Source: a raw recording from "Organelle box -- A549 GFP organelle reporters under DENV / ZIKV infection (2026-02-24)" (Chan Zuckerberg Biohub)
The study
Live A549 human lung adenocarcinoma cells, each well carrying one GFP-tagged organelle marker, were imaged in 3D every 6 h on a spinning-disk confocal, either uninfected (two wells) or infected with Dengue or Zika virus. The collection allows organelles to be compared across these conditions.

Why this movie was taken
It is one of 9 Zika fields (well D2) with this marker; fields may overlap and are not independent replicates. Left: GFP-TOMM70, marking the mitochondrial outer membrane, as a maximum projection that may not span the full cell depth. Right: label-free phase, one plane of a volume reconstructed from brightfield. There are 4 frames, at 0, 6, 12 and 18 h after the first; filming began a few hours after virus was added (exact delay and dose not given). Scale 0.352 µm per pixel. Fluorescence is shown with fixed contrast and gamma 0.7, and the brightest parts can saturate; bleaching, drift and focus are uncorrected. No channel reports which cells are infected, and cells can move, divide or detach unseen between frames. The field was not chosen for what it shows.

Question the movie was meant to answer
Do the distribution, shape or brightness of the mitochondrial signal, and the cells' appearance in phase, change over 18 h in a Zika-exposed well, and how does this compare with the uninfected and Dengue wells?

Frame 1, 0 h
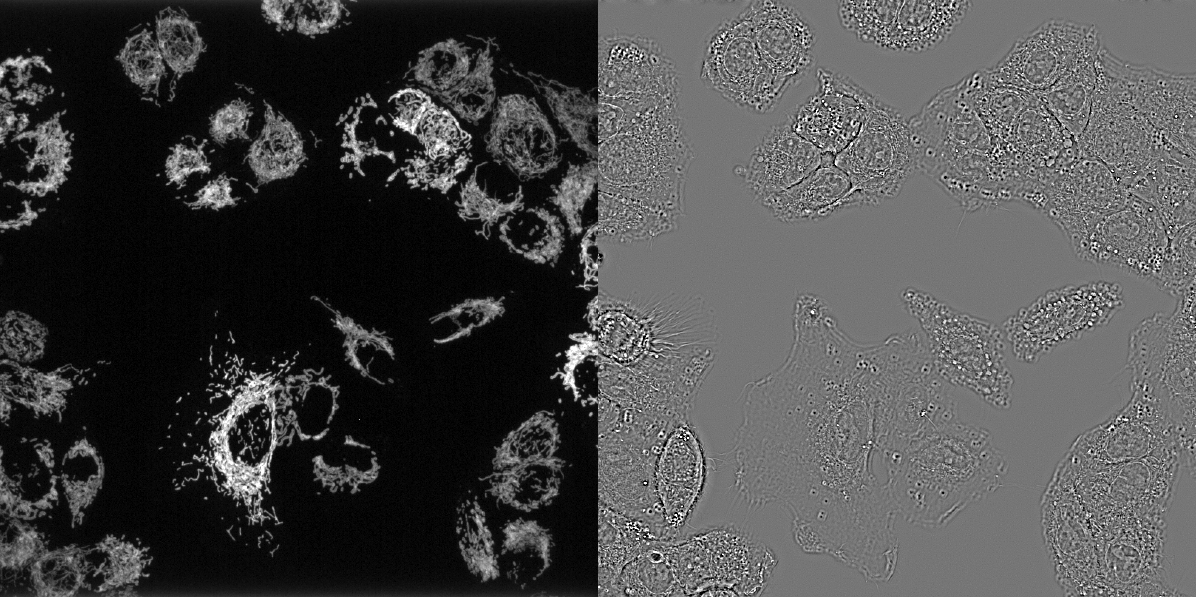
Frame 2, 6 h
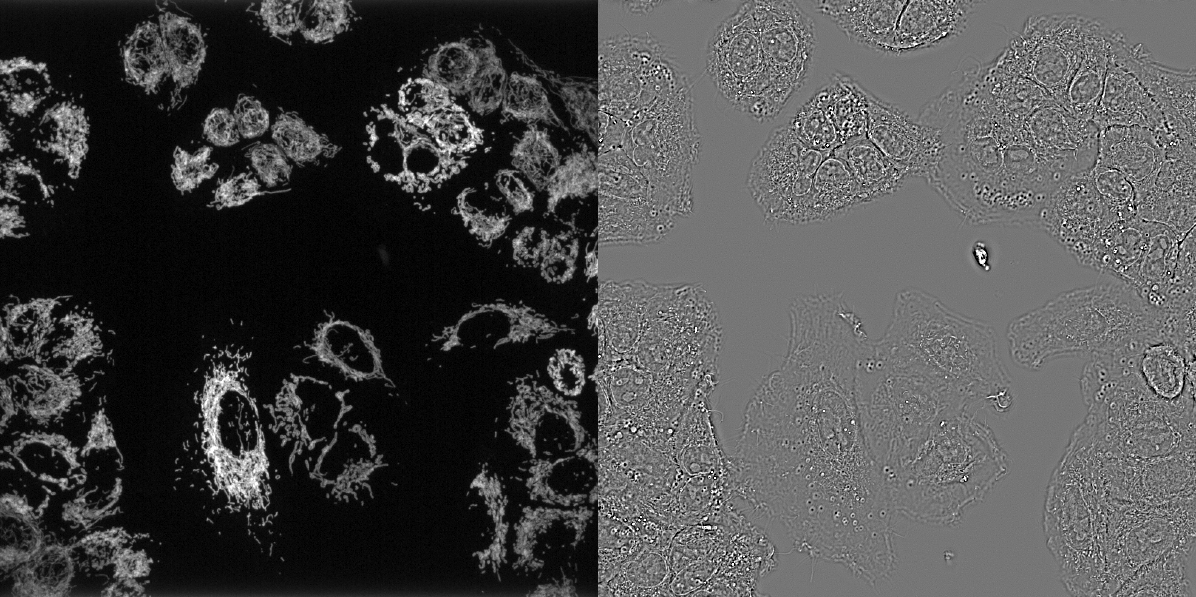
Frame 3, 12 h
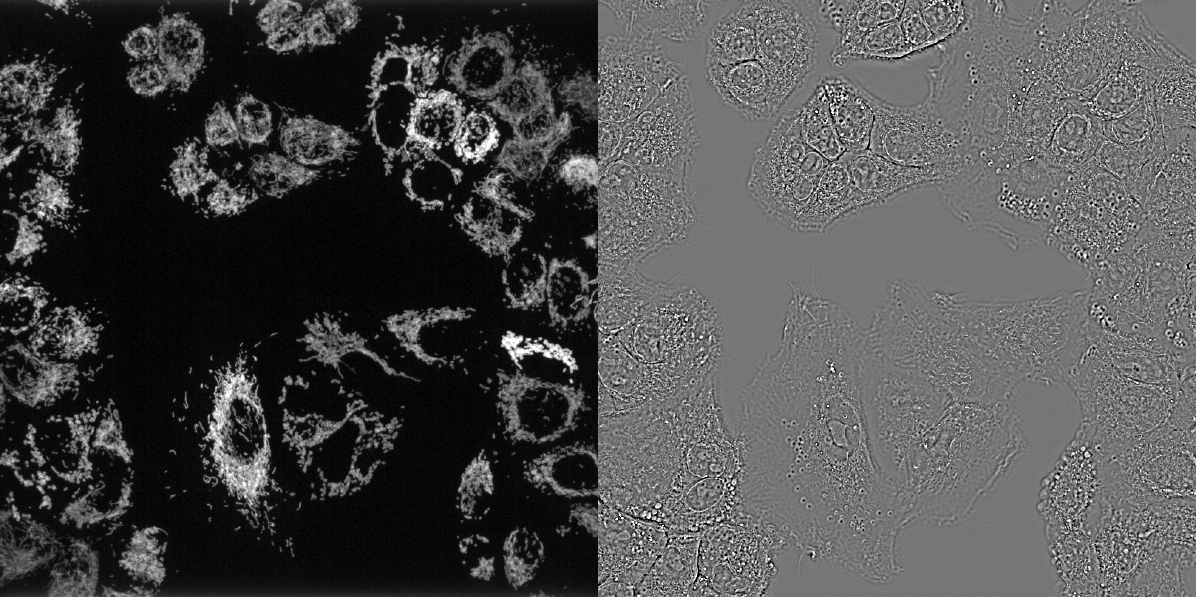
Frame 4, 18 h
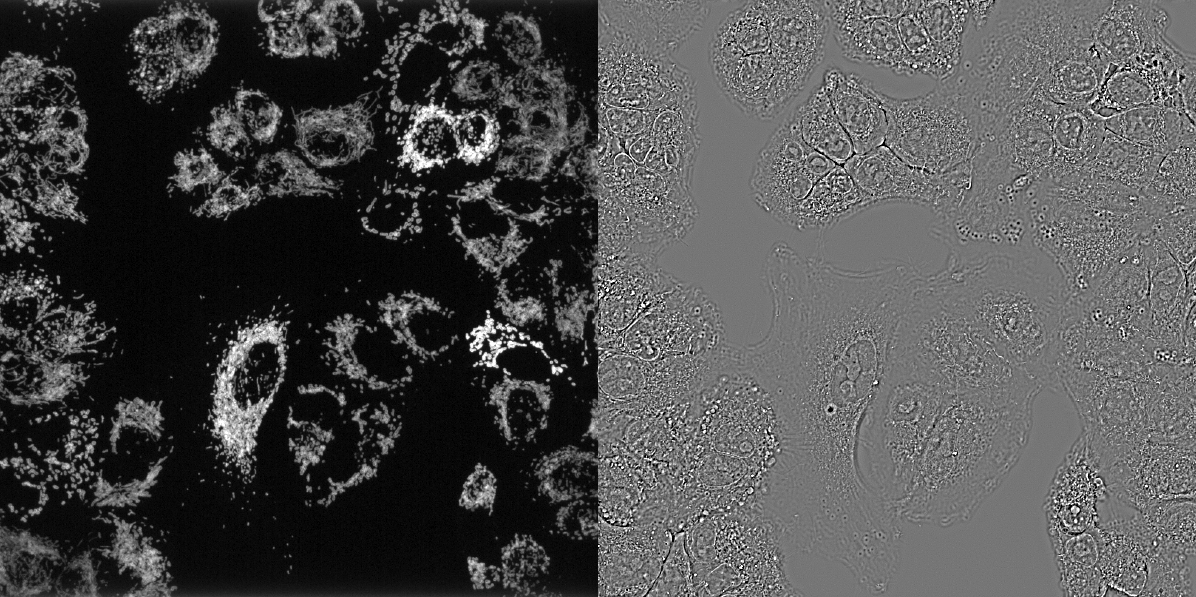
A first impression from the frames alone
Mitochondria become separate thick pieces, several of them hollow: swollen shells or doughnuts rather than plain fission?. Seen: at 0 h the sparse cell here has thick but largely connected mitochondria. At 6 h thick pieces, some apparently pale-centred, border two large mitochondria-free areas. By 18 h a sparse cell at this edge holds mostly separate short ovals and rings, several with dark centres, while dim neighbours keep fine threads. Known: TOMM70 lies in the outer membrane, so a swollen mitochondrion can look like a hollow shell. Looped doughnut mitochondria form under stress in other cells. Inference: the shortening measured in the notes may include swelling or self-looping, which piece counts cannot separate from fission. At 0.352 µm per pixel only wide objects would look hollow, so this needs better resolution.

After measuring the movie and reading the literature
Mitochondria break into short, thick, mostly un-hollow pieces
In two filmed fields of one Zika-exposed well, mitochondria became more broken into short pieces over 18 hours, but clearly hollow pieces were rare (3 of 379 measured) and no commoner than in uninfected wells (5 of 256).

First, what could not be tested: single z-planes, a matrix marker and an infection marker are absent. Whether an individual pale centre is a swollen interior, and whether Zika is the cause, therefore remain open.

The separation into pieces is real. At the upper-right island's edge, thick, largely joined mitochondria at 0 h become mostly short ovals by 18 h, while dim neighbours keep threads. A second Zika field does the same. Isolated pieces rise from 68 to 207 and from 88 to 172 in the two Zika fields, against 85 to 128 in both uninfected fields. Relative to mitochondrial area, the uninfected counts hardly change. Dengue changes weakly. A stricter count, however, did not separate one Zika field from one uninfected field (39 to 65 against 39 to 72).

The hollow reading holds up poorly. Averaged across the short axis, nine pieces in the named cell are flat-topped, centre at 97% of maximum. At 18 h a dip of at least 10% was found in 3 of 379 isolated pieces in Zika, 2 of 301 in Dengue and 5 of 256 in uninfected fields. A looser detector did give this field its highest count, 29, at 18 h, but the second Zika field had only 10. By eye most of the 29 are rods side by side or crossing threads, a few have true dark centres, and uninfected cells contain crisp rings. The two mitochondria-free areas at 6 h match nucleus-like outlines.

Projection and size reduction could both create rings by overlap and hide thin shells by blur; synthetic rings below about 1.6 px radius escaped detection. Enlarging solid rods produced only very shallow dips, and the named cell is not saturated.

Swelling is undecided but weakly supported. Isolated Zika pieces averaged 3.21 px at 18 h against 2.90 in uninfected, with no difference at 0 h. Dengue also exceeded uninfected, and pieces are not independent. Sparse-skeleton widths showed no difference, and in the named region skeleton width fell while isolated pieces were unchanged within error, 1.3 to 1.4 µm.

The best explanation, inferred, is fragmentation of already thick mitochondria with at most slight swelling. No paper accompanies the data. The nearest opened paper reports short rods and swollen mitochondria in Zika-infected neural cells (PMC7785723); fragmentation is also known in RPE cells (PMC7381349). What remains new is only the live outer-membrane record in A549.

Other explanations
1. Swelling into shells, 20%. For: flat tops, the small 18 h width excess, published swollen mitochondria in Zika-infected neural cells. Against: named region no wider in one measure and narrower in another, deep dips in 3/379, no ring excess in Zika_3, width excess also in Dengue.
2. Doughnut mitochondria as the main form, 4%. For: occasional closed rings and the count of 29. Against: crisp rings in uninfected cells; 5/256 uninfected against 3/379 Zika.
3. Hollow look made chiefly by display, 4%. Enlarging solid model rods gave centre/maximum of at least 0.987, so resizing alone makes only very shallow dips; named-cell pixels reach 239, unsaturated, although the bright pair and right-edge cell do saturate. The archive's size reduction and maximum projection could create or hide rings and could not be tested.
Separately, for the cause of fragmentation: a well effect, light exposure or crowding is not excluded. Uninfected raw piece counts rise too (85 to 128).

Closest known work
Nearest, PMC7785723 (passages opened): Zika-infected neural stem cells and SNB-19 cells at 24 h show short rods and swollen puncta by MitoTracker, and swollen, cristae-poor mitochondria by electron microscopy. Same: short, thick pieces after Zika exposure. Differs: neural cells, fixed time. Left as new: only a live outer-membrane time course in A549, with infection unmarked. Its discussion cites elongation in Huh7 (Chatel-Chaix 2016, not opened).
PMC7381349 (passages opened): fragmentation and loss of potential in Zika-infected RPE cells; fixed at 48 h for imaging.
PMC13106158 (passages opened): loss of cristae and membrane integrity in Zika-infected HTR-8 trophoblasts.
PMC12474462 (passages opened): automated analysis of mitochondrial damage in electron micrographs of Zika- or SARS-CoV-2-infected cells.
PMC10539660 (abstract only): Zika NS4A and mitochondrial fission in JEG-3 cells.
PMC5320486 (abstract only): oxidative stress makes spherical mitochondria, Drp1-dependent, without virus.

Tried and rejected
A strict isolated-object ring detector, calibrated on synthetic solid and ring objects, found almost nothing in real frames and misses small rings, so its negative is limited. An earlier rim/core measure was biased by edge pixels and dropped. Skeleton widths over all mitochondria are dominated by crowding; the sparse-only version showed no condition difference and counts against swelling. Whole-field enclosed-dip counts mainly register gaps between threads. A third uninfected field could not be opened. Scoring was not blind.

